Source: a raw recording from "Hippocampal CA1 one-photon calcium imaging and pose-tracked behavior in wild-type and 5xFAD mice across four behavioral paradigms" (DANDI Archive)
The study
An open dataset of head-mounted miniscope recordings from freely moving mice in open fields and a contextual fear task, made for asking how CA1 cells represent place, movement, objects and context across days, genotypes and treatments.

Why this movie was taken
It is one of 201 sessions, not chosen for what it shows. Wild-type female F29, 11 months old, is in the fear-conditioning chamber for the first time, a week before any shock or injection in this task. Dorsal CA1 is imaged through a GRIN lens; virally expressed GCaMP6s brightens as calcium rises. Left: fluorescence. Right: local dF/F above each pixel's 30th percentile, with diffuse background removed, black (0) to white (+32.3%); field-wide changes show only on the left. The clip covers 59.56 s, starting 41 s into the session; 178 frames, each averaging 10 raw frames (about 0.34 s), so faster changes are blurred. Pixels are 2.5 µm. Rigid motion correction was applied (largest shift 3.6 px); bleaching was not corrected. Body motion, scored in 2 s bins, is highest at about 34-36 s and 58-60 s; no freezing bout of 1 s or more was scored. The view may be rotated or mirrored.

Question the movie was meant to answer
Where and when does calcium change in CA1 while a mouse explores a new chamber, and does this relate to its movement?

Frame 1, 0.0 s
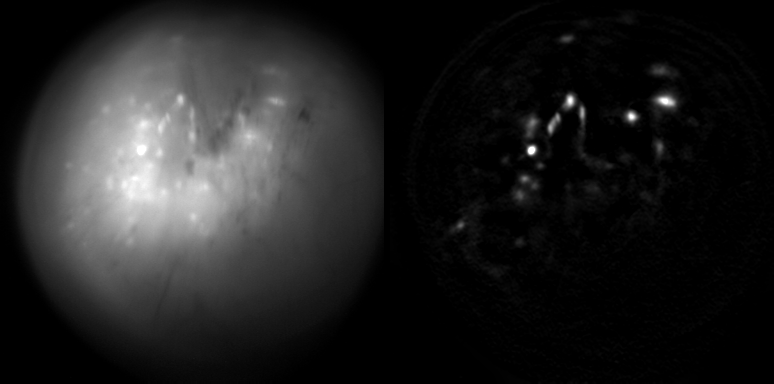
Dorsal CA1 is a thin sheet of excitatory pyramidal neurons, interspersed with inhibitory interneurons. The pyramidal cells receive input from CA3 and entorhinal cortex and usually fire sparsely, often in bursts when the animal occupies a particular place. Spiking opens voltage-gated calcium channels, and GCaMP6s reports the calcium that enters. In other recordings its signal outlasts the spikes by a second or more, so a bright cell marks recent firing rather than spikes at that instant. This female is meeting the chamber for the first time, so the recording asks which cells are recruited as she explores, and whether they follow her movement. No shock has been given, so nothing here reflects learned fear of this place.

At this moment only a few cells carry raised calcium. Compact, soma-like spots stand well above their own baselines on both sides of the dark, branching blood vessels, while most of the field is near baseline in dF/F. Many spots bright in raw fluorescence are weak in dF/F, so they probably reflect strong expression or steady calcium. Streaks form an arch beside a vessel; they may be cells or processes partly shadowed by it, or vessel-edge changes from tissue movement or blood flow. The diffuse glow is probably out-of-focus neuropil and deeper cells.

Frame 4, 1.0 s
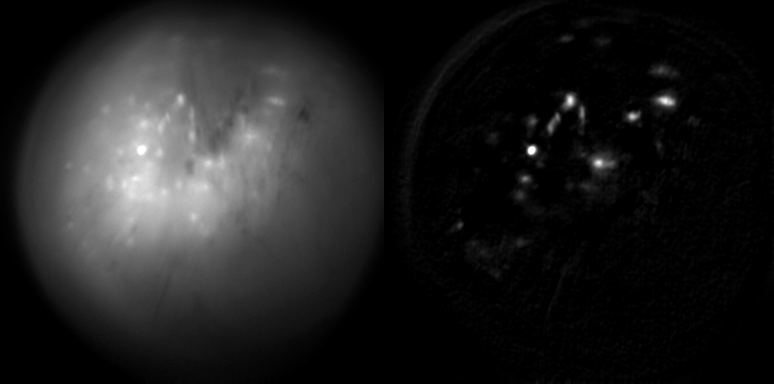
A CA1 neuron at the fork of the dark vessels has just fired, probably in a short burst. It was near baseline at the start, is detectable by 0.3 s and clearly bright by 0.7 s, and holds at 1.0 s. The same spot emerges in raw fluorescence, so this is a real local rise in calcium. A climb over two or three frames suits calcium entering during a burst and GCaMP6s taking time to respond. The fainter halo may be its dendrites, neighbouring neuropil or scattered light.

Its neighbours do not join it: the brightest soma stays high, suggesting continued firing or slow clearance, while a cell across the vessel and the arch's limbs dim. This fading in place could be calcium being pumped out after earlier spikes, but faint changes at the field's rim and along a lower vessel suggest slight tissue movement, so the arch remains ambiguous. One cell's onset cannot yet be tied to place or movement.

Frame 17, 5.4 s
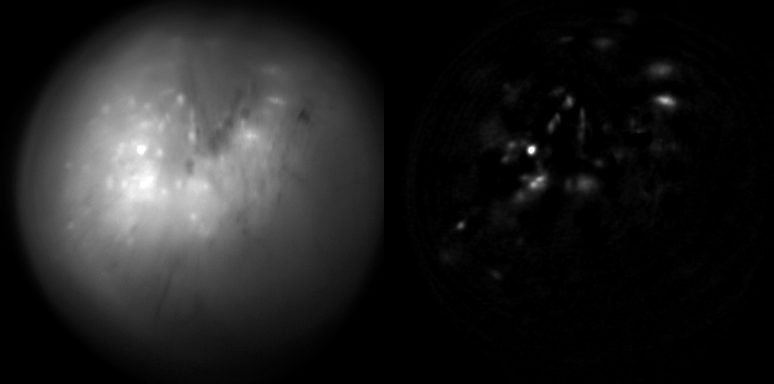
The active set of CA1 neurons turns over within seconds. The neuron at the vessel fork keeps a little over half its peak signal at 2.4 s, about a third at 3.7 s and a fifth at 5.0 s, a decay with a time constant near 2.6 s that fits calcium clearance and slow GCaMP6s unbinding after a burst that has ended. A small cell beside the brightest soma appears by 1.7 s and then fades. By 5.4 s a tight group farther below that soma lights up, after a weak start at 4.7 s, and raw fluorescence rises there too. These cells may share input, but scatter from one or two could blur into several.

A diffuse patch below the fork rises as the fork neuron fades, dims, then partly recovers, probably reflecting out-of-focus cells or neuropil. The brightest soma stays high throughout, so slow clearance alone is unlikely; repeated firing or lastingly high calcium fits better. The arch dims gradually even as the rim signal disappears and faintly returns, weakening the tissue-movement explanation, though blood flow remains possible.

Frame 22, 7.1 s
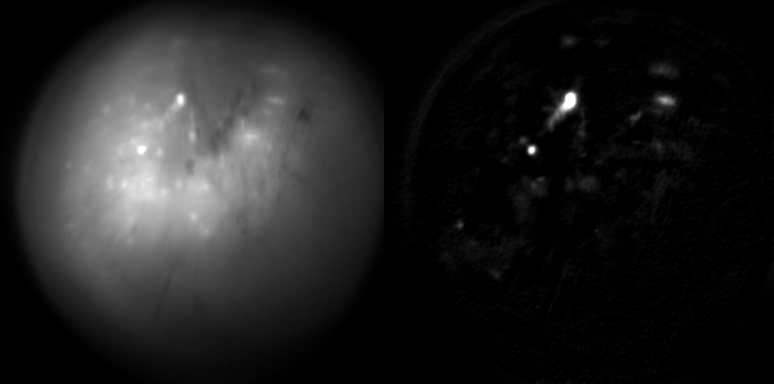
A neuron at the top of the arch is now firing strongly, probably in repeated bursts. Its soma begins to climb by about 6.1 s and is still rising at 7.1 s, in raw fluorescence too, so calcium is entering faster than the cell clears it. The arch limb pointing toward the persistently bright soma brightens with it and becomes a continuous, tapering extension. That makes this limb, at least in part, probably one of the cell's dendrites, filled with calcium by back-propagating spikes or local input. The other limb fades, so it is a separate source. CA1 pyramidal dendrites mostly run along the viewing axis, so a sideways process could mean a tilted cell or an interneuron; scattered light may add to it.

The tight group and the diffuse patch fade meanwhile, as calcium clears. Rim and vessel-edge signals return, suggesting slight tissue movement, but that cannot explain so strong and local a rise. The bright soma persists.

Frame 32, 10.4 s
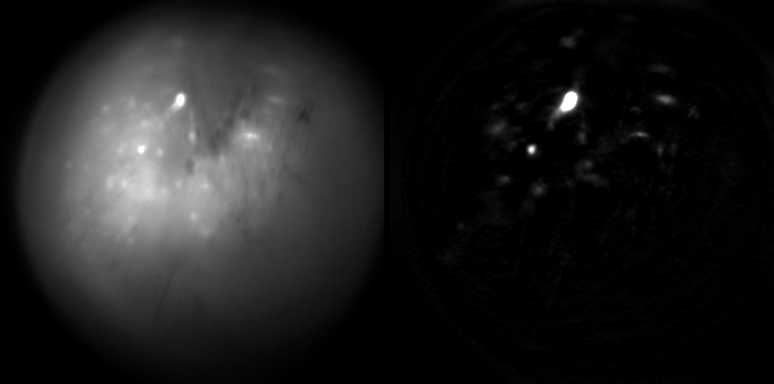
The neuron at the top of the arch keeps firing, or at least keeps its calcium high: its soma stays saturated in dF/F for more than three seconds, so any further rise or early decline is hidden. Short processes fan out from it by 7.7-8.1 s, beside the main limb, strengthening the case for dendrites; an interneuron or a tilted pyramidal cell would both still fit. By 10.4 s these processes have dimmed while the soma has not. Thin dendrites often clear calcium faster because of their high surface-to-volume ratio, so firing may be easing.

Several other cells brighten together at 8.1-8.7 s, below the vessel fork and below the persistent soma, with a spot above the arch joining, then fade over about two seconds. That suggests a brief shared drive. Rim signals vanish at the same time, so a tissue shift may contribute, though the gradual fading suits calcium clearance. A neuron across the vessel also takes up calcium: its raw fluorescence climbs from about 17% to 31% above its surroundings between 8.1 and 10.1 s and stays up. The thin crescent seen there from 9.8 s is probably the part of this bright cell that clears its own high baseline, although a tissue shift of a few micrometres over these seconds may shape its edge.

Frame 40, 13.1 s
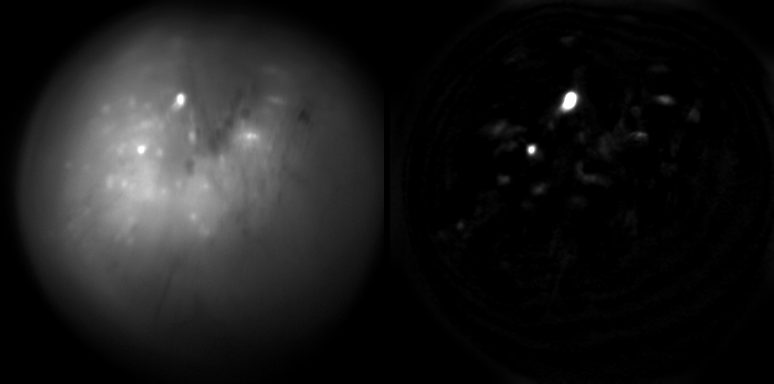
The neuron at the top of the arch is probably past its strongest firing and slowly clearing calcium. Its saturated soma narrows gradually between 10.4 and 13.1 s, and the main limb shrinks to a short stub in both raw fluorescence and dF/F. The limb fading ahead of the soma continues the pattern expected of thin dendrites, although scattered light from a dimming soma would shrink too. The soma is still very bright, so occasional spikes may be slowing its decline.

The persistently bright soma dips slightly around 11.4 s and then recovers by 12.8-13.1 s, while the arch-top neuron declines. This modest rebound supports renewed firing rather than simply trapped calcium, and shows the two cells are not following one common drive.

Faint, grainy signal around the vessel fork strengthens by 11.4-12.1 s and then weakens, with a lower vessel's outline appearing alongside it. Blood flow or slight tissue movement explains that better than neuronal firing.

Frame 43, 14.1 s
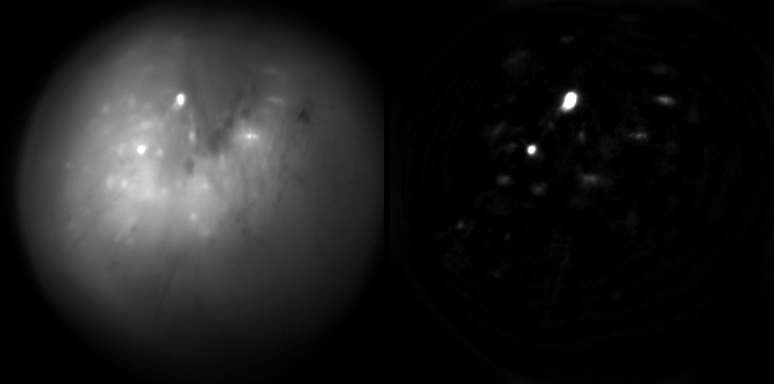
The two most active CA1 neurons hold their calcium high while the population around them changes little. The arch-top soma stays above the dF/F ceiling, but its saturated area keeps shrinking at the earlier pace, by about a tenth over this second, so slow clearance continues and its limb stays a short stub. The persistent soma keeps the level it regained, which again fits continued firing, although it too is at the ceiling and small changes are hidden.

The diffuse glow across the cell-rich region rises modestly in raw fluorescence by 13.8-14.1 s, from the lowest level of the clip so far, without a matching wave of bright somata. That could be shared input raising calcium in neuropil and out-of-focus cells, but a change in blood volume or focus would look similar. Within it, the patch below the vessel fork becomes more compact and brighter, probably weakly active cells or neuropil lying out of focus.

The grainy signal around the fork disappears within a second while these somata persist, supporting its vascular or movement origin. The glow's low point does fall in two quiet bins of scored movement, but one dip cannot tie it to her behaviour.

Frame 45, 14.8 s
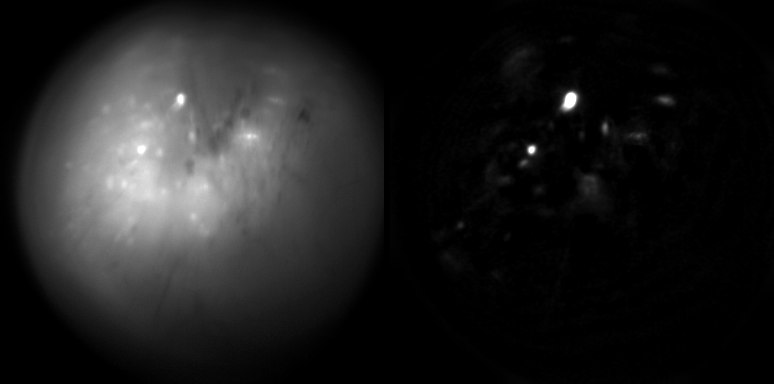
Calcium rises in the diffuse tissue of CA1, or from cells below the focal plane, while the two leading somata stay bright. The raw glow across the cell-rich region keeps brightening through 14.8 s, and the patch below the vessel fork spreads into a broad haze. Neuropil or several deeper cells would fit, although blood volume or focus could still contribute. Scored movement also picks up from 14 s, so the glow could accompany it.

A neuron lying between the arms of the vessel fork begins to fire. It is at baseline at 14.5 s and clear at 14.8 s, and in raw fluorescence it climbs to about 16% above its dark surroundings in that single step. The corrected tissue moves by less than half a micrometre, so a shifting vessel edge is an unlikely cause.

Beside the persistent soma, a short oblique streak appears by 14.8 s in both raw fluorescence and dF/F. It is probably a neighbouring cell or process starting to take up calcium. Small spots below the persistent soma dim, partly perhaps because the surrounding haze is subtracted.

The arch-top soma is still saturated at its centre, but that area keeps narrowing, so it is still clearing calcium.

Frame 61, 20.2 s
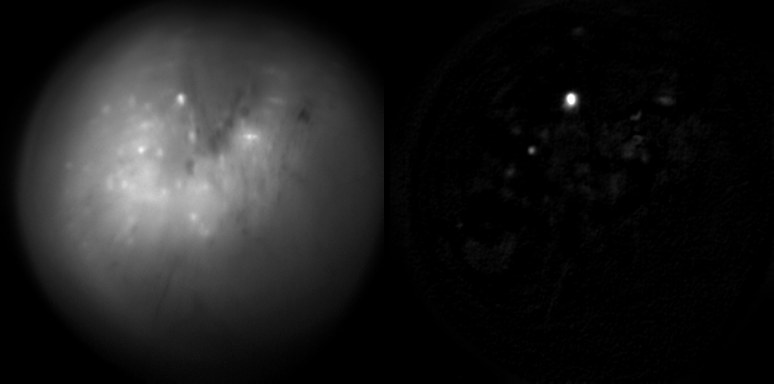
The two leading CA1 neurons are now clearing calcium, probably because their firing has slowed or stopped. The long-bright soma fades progressively from about 17 s and is weak in dF/F by 20.2 s, its deepest fall so far, so its high calcium was a prolonged active state, not a fixed property. The arch-top soma narrows steadily and loses its stub; its centre still exceeds the dF/F scale, but it has come off the ceiling in raw fluorescence.

Before this decline, the neuron between the fork's arms completes a burst. It peaks at 15.1 s, about a third brighter than its surroundings in raw fluorescence, then decays in place with a time constant near 1.7 s, as expected of calcium clearance and GCaMP6s. Spots on the fork's far side strengthen as it fades, and a small cell beside the long-bright soma peaks near 16.5 s. Diffuse patches below them become prominent at 16.5-17.5 s, then fade along with the raw glow. Shared input to neuropil and deeper cells could explain this, though blood volume or focus might contribute. Rim and vessel-edge signals peak near 19.2 s, suggesting tissue movement, but the somata stay dimmer as the rim signal weakens.

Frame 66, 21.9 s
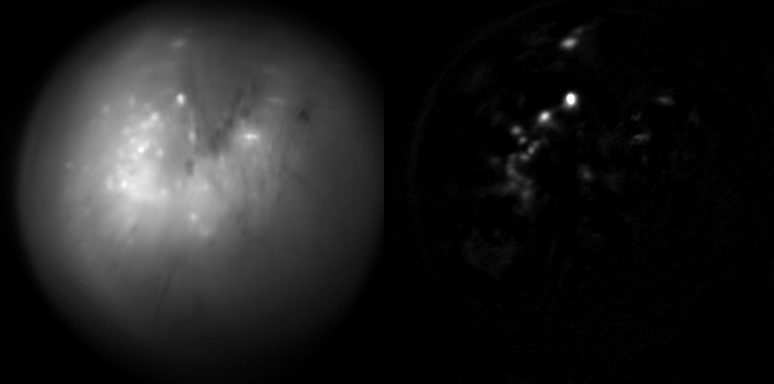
A local group of CA1 neurons is being recruited one after another, rather than firing as one synchronous burst. A cell near the long-bright soma rises first, at 20.5 s, and another beside it follows by 20.9 s. The oblique streak next to that soma reappears by 21.5 s, and a chain of spots below sharpens by 21.9 s, with raw fluorescence brightening in the same region. Shared excitation reaching cells at different times could explain this, and scatter may merge several of them. An orderly travelling wave does not fit well, because cells above and below start within about a second in mixed order.

At 21.9 s a compact spot brightens abruptly between this group and the arch-top soma, while that soma barely changes. It is a separate cell: it lies about 25 µm off the arch-top neuron's limb and stayed at baseline while that limb was lit. A source above the arch is silent until 20.9 s, then jumps by 21.2-21.5 s, so it joins the same burst of recruitment.

The long-bright soma stays weak amid these active neighbours, so the local drive is selective. Rim signals stay modest, making tissue movement an unlikely cause. Scored movement is among the lowest of the clip in this bin, so such recruitment does not need vigorous movement.

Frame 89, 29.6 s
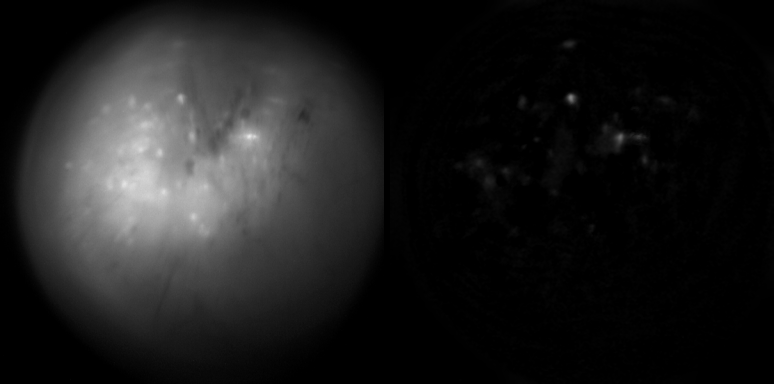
The sequential burst in the local CA1 group is ending, and activity shifts to tissue beside the vessel fork. The chain of cells thins by 23.2 s, and the spot between the group and the arch-top soma fades steadily to near baseline by 28.3 s, with a time constant near 2.2 s, as expected if firing stops and calcium is pumped out. The group is not wholly silent: one cell fires again, peaking at 24.2 s, and a close pair flares at 26.9 s, then fades, so cells still fire in turn.

The arch-top soma leaves the dF/F ceiling by about 26 s and declines throughout with a time constant of 11-12 s, four to five times slower than the fork neuron, so occasional spikes or a large calcium load probably prolong it. The source above the arch dips by 24.9 s and rebounds by 25.6 s, so it is driven separately.

Beside the fork, the faint streak lies on the cell that has stayed raised in raw fluorescence since about 10 s. At 29.3-29.6 s a compact spot and haze appear at its inner end, in raw fluorescence too, while the broader glow stays level. A neighbouring cell and nearby neuropil are probably becoming active.

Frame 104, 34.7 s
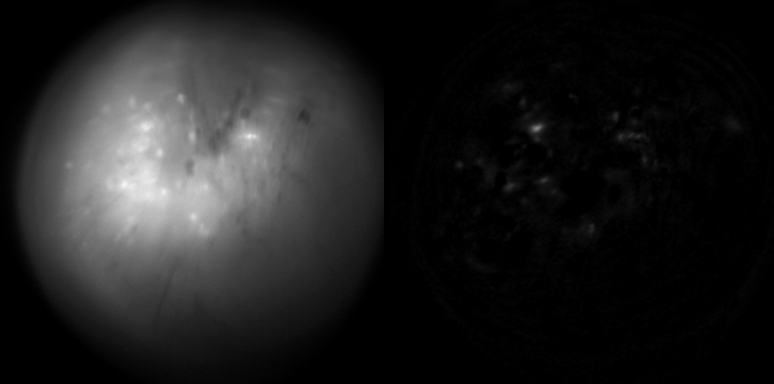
Activity passes from the cells that led the last few seconds to a new CA1 neuron in the cell-rich region, just as scored body movement reaches its 34-36 s peak. This cell is not evident at 33.6 s but is bright by 34.7 s in both raw fluorescence and dF/F, a climb of about a second or less that suits a burst. Nearby spots strengthen with it, and the raw glow across this region rises. That could be shared input reaching somata and neuropil as she moves, but one coincidence cannot establish the link, and blood volume or focus may contribute.

The arch-top soma finally returns almost to baseline, and the source above it fades too. Beside the fork, the streak stays active through 33.6 s, then breaks into weaker spots.

A crescent and rim signals appear together at 33.0 s and mostly vanish by 33.6 s, suggesting a tissue shift. Faint rim signals return at 34.7 s, but cannot easily explain one compact, bright soma.

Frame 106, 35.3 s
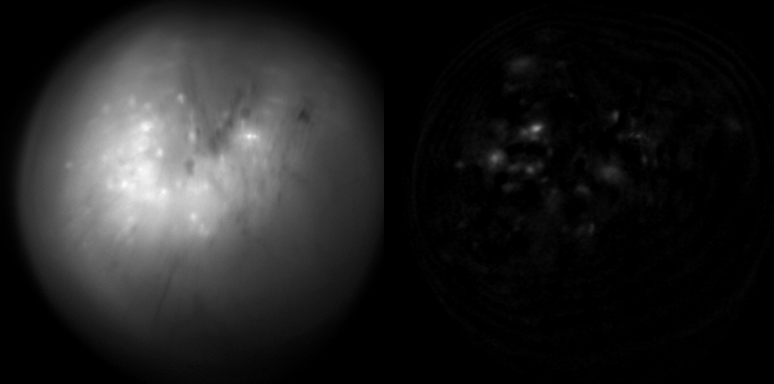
CA1 recruitment widens while scored movement is at its peak. The neuron that fired by 34.7 s stays bright, and by 35.0 s weaker sources between it and the outer edge of the cell-rich region rise. At 35.3 s one of these is a distinct bright spot in dF/F, with only a faint counterpart in raw fluorescence, and several neighbours strengthen with it. Bursts begun within a fraction of a second of each other, under shared excitation, could explain this.

Diffuse tissue joins in: a broad patch well above this group grows over both frames, the familiar haze below the fork returns, and the raw glow is about 15% above its level two seconds earlier. Their soft outlines suit neuropil or deeper cells, though blood volume could add to the glow. Tissue movement explains little of it. The corrected tissue shifts by well under a micrometre, and steadily bright somata keep their contrast against their surroundings, so they have not gone out of focus. The compact spots also rise selectively while those beside the fork mostly weaken. The link to movement remains a coincidence of timing.

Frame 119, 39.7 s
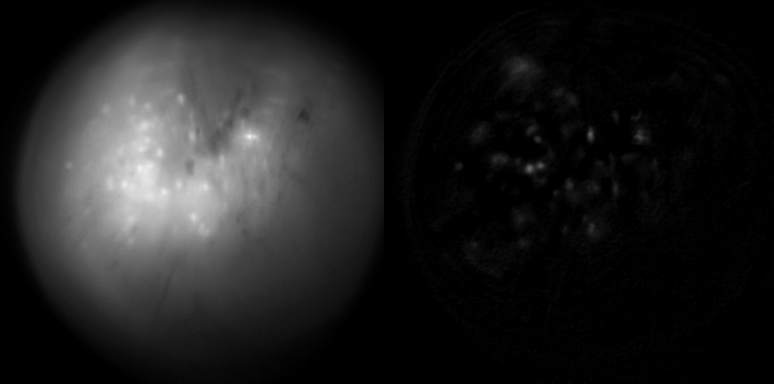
The CA1 neurons recruited at the movement peak are giving way to other members of the same group. The cell that fired by 34.7 s fades from 36.0 s and is weak by 37.7 s. The one nearer the outer edge stays bright through 36.7 s before dimming, while a tight cluster on the inner side strengthens by 37.7 s and partly fades by 39.7 s. Staggered bursts followed by calcium clearance explain this better than one shared burst. The haze below the fork spreads until 36.7 s and is largely gone by 37.7 s. The raw glow stays high until about 38.7 s and then falls. Scored movement is still raised at 36-38 s and drops sharply after, so the glow follows it with about the lag expected of GCaMP6s, but input unrelated to movement would also fit.

A neuron beside the near arm of the fork fires. It is at baseline at 36.7 s, bright by 37.0 s in raw fluorescence too, and then decays with a time constant near 3 s. A branched streak lights with it and fades sooner, by about 38.7 s, so it is probably one of its dendrites rather than a vessel edge. Widespread grain and rim signals at 38.4 s suggest tissue movement, but come after this rise. The upper diffuse patch regrows by 39.0 s, probably from neuropil or deeper cells.

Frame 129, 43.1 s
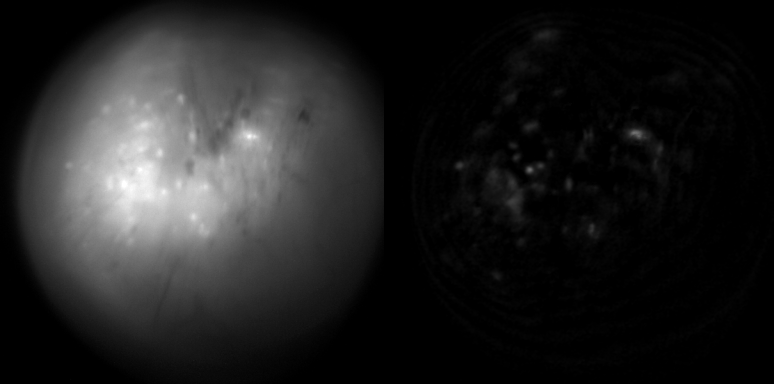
A neuron across the vessel fork from the cell-rich region fires or gains calcium. It is the cell whose raw fluorescence has stayed raised since about 10 s. At 39.7-40.7 s its dF/F signal is broken into stripes with a crescent beside it, so slight tissue movement and its own high baseline probably shape the early part. From 41.4 s it becomes one compact source, peaks at 42.4 s with a further raw rise of under 10%, and dims by 43.1 s. That rise over about a second suits a burst or short run of spikes. It starts in a quiet bin of scored movement and peaks as movement picks up again at 42-44 s, so the timing does not decide between the two. A faint curved streak beside it could be a process or a vessel edge.

In the cell-rich region, two adjacent cells stay active but trade places as the brighter one, which suggests separate firing on a shared drive. Beside them, a broad haze builds from 42.1 s as the raw glow rises, probably from neuropil or deeper cells, with blood volume or focus possible. The upper diffuse patch stretches and fades. The neuron beside the near arm of the fork keeps declining towards baseline, as calcium clearance after its burst predicts, until only faint streaks remain by 43.1 s.

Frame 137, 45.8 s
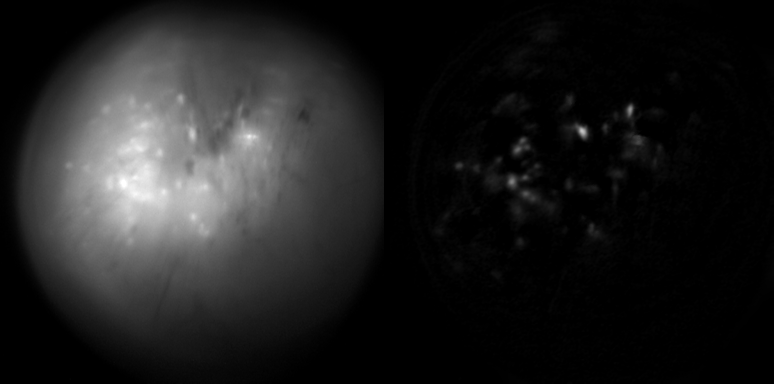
CA1 firing in the cell-rich region resolves from diffuse haze into distinct cells. One soma emerges within the haze at 43.4 s, peaks near 43.7 s, stands out as the haze recedes, then dims partly. Input arriving in neuropil before this cell fired could explain the order, though some of the haze may have been the cell's own scattered light. A cluster above it strengthens by 44.8 s and changes shape through 45.8 s, while a short streak appears below, consistent with staggered recruitment of neighbours.

Around the vessel fork three neurons fire in quick succession. The one between the arms, which last fired at 15.1 s, fires first and peaks at 44.1 s. One beside each arm then jumps up together between 44.4 and 44.8 s, peaking at 45.1 s. All three brighten in raw fluorescence, by about a tenth to a quarter relative to their surroundings, and then decay, while corrected tissue moves by less than a micrometre, so bursts under partly shared input fit better than movement against the vessels. The source across the fork breaks into a ragged patch meanwhile.

The soma in the haze starts while scored movement is moderately raised; the pair beside the arms fires after it falls.

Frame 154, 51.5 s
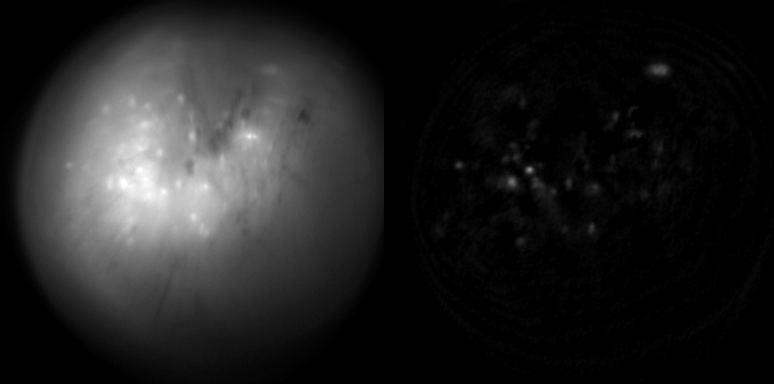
CA1 activity is recruited at the edges of the imaged population while the sources at the vessel fork clear calcium. The two fork sources dim over about three seconds, the brighter almost gone by 49.5 s, a decay with a time constant near 2.5 s that suits calcium clearance after a burst.

In the cell-rich region, the soma that emerged at 43.4 s fires again. It flares with a halo at 46.8 s, in raw fluorescence too, and stays bright to 50.5 s, so it probably keeps firing. As it dims by 51.5 s, a compact neighbour appears, again a handover within the group.

The source above the arch flares once more at 46.1-46.4 s, about 20 s after its last rise. Far beyond the fork, a source appears by 47.8 s, peaks near 48.1 s and is still bright at 51.5 s, with a matching raw spot. Probably a neuron firing repeatedly, it loses a faint tail by 49.5 s, perhaps a process or scatter. Haze below the fork swells at 47.8-48.5 s, then recedes. The raw glow instead swells by 46.8-47.4 s, dips, and climbs about 10% from 49.8 to 51.5 s as scored movement rises again, so neuropil, deeper cells or blood volume may be following her movement. The far source itself starts in a quiet bin.

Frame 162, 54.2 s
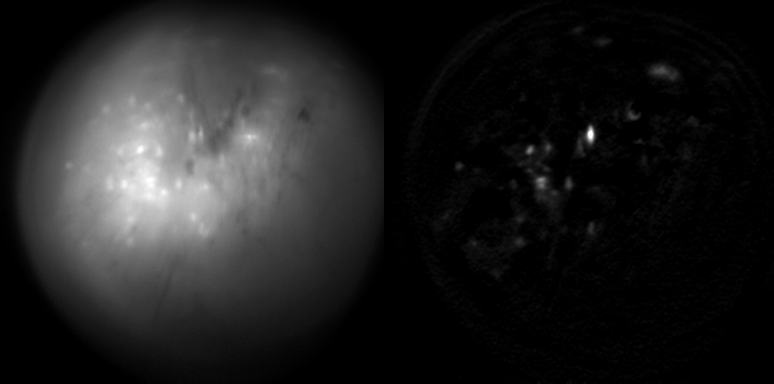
The CA1 neuron beside the near arm of the vessel fork that fired at 37.0 s fires again, more strongly, probably in a high-frequency burst. It is silent at 52.2 s, clear by 52.5 s and saturated in dF/F by 52.8 s, when a matching spot stands out in raw fluorescence. The same branched processes light up with the soma as in its first burst, extend toward the cell-rich region, then largely fade by 54.2 s. In unsaturated raw fluorescence the branch keeps only about a fifth of its peak rise by then, the soma about three quarters. Calcium entering dendrites with back-propagating spikes, then clearing faster from these thin branches, explains this well, and the repeat makes vessel shadow an unlikely source of the pattern. The arch-top neuron lies about 100 µm away and stays at baseline.

Two weaker sources far above the fork rise by 52.8 s and dim by 54.2 s, so some drive may be shared. In the cell-rich region, a hazy group peaks near 52.5 s, then different spots become prominent by 54.2 s. One is the long-bright soma of the first 20 s, which brightens again from 53.8 s. Scored movement is moderately raised here but far from its peaks, so strong firing does not require peak movement.

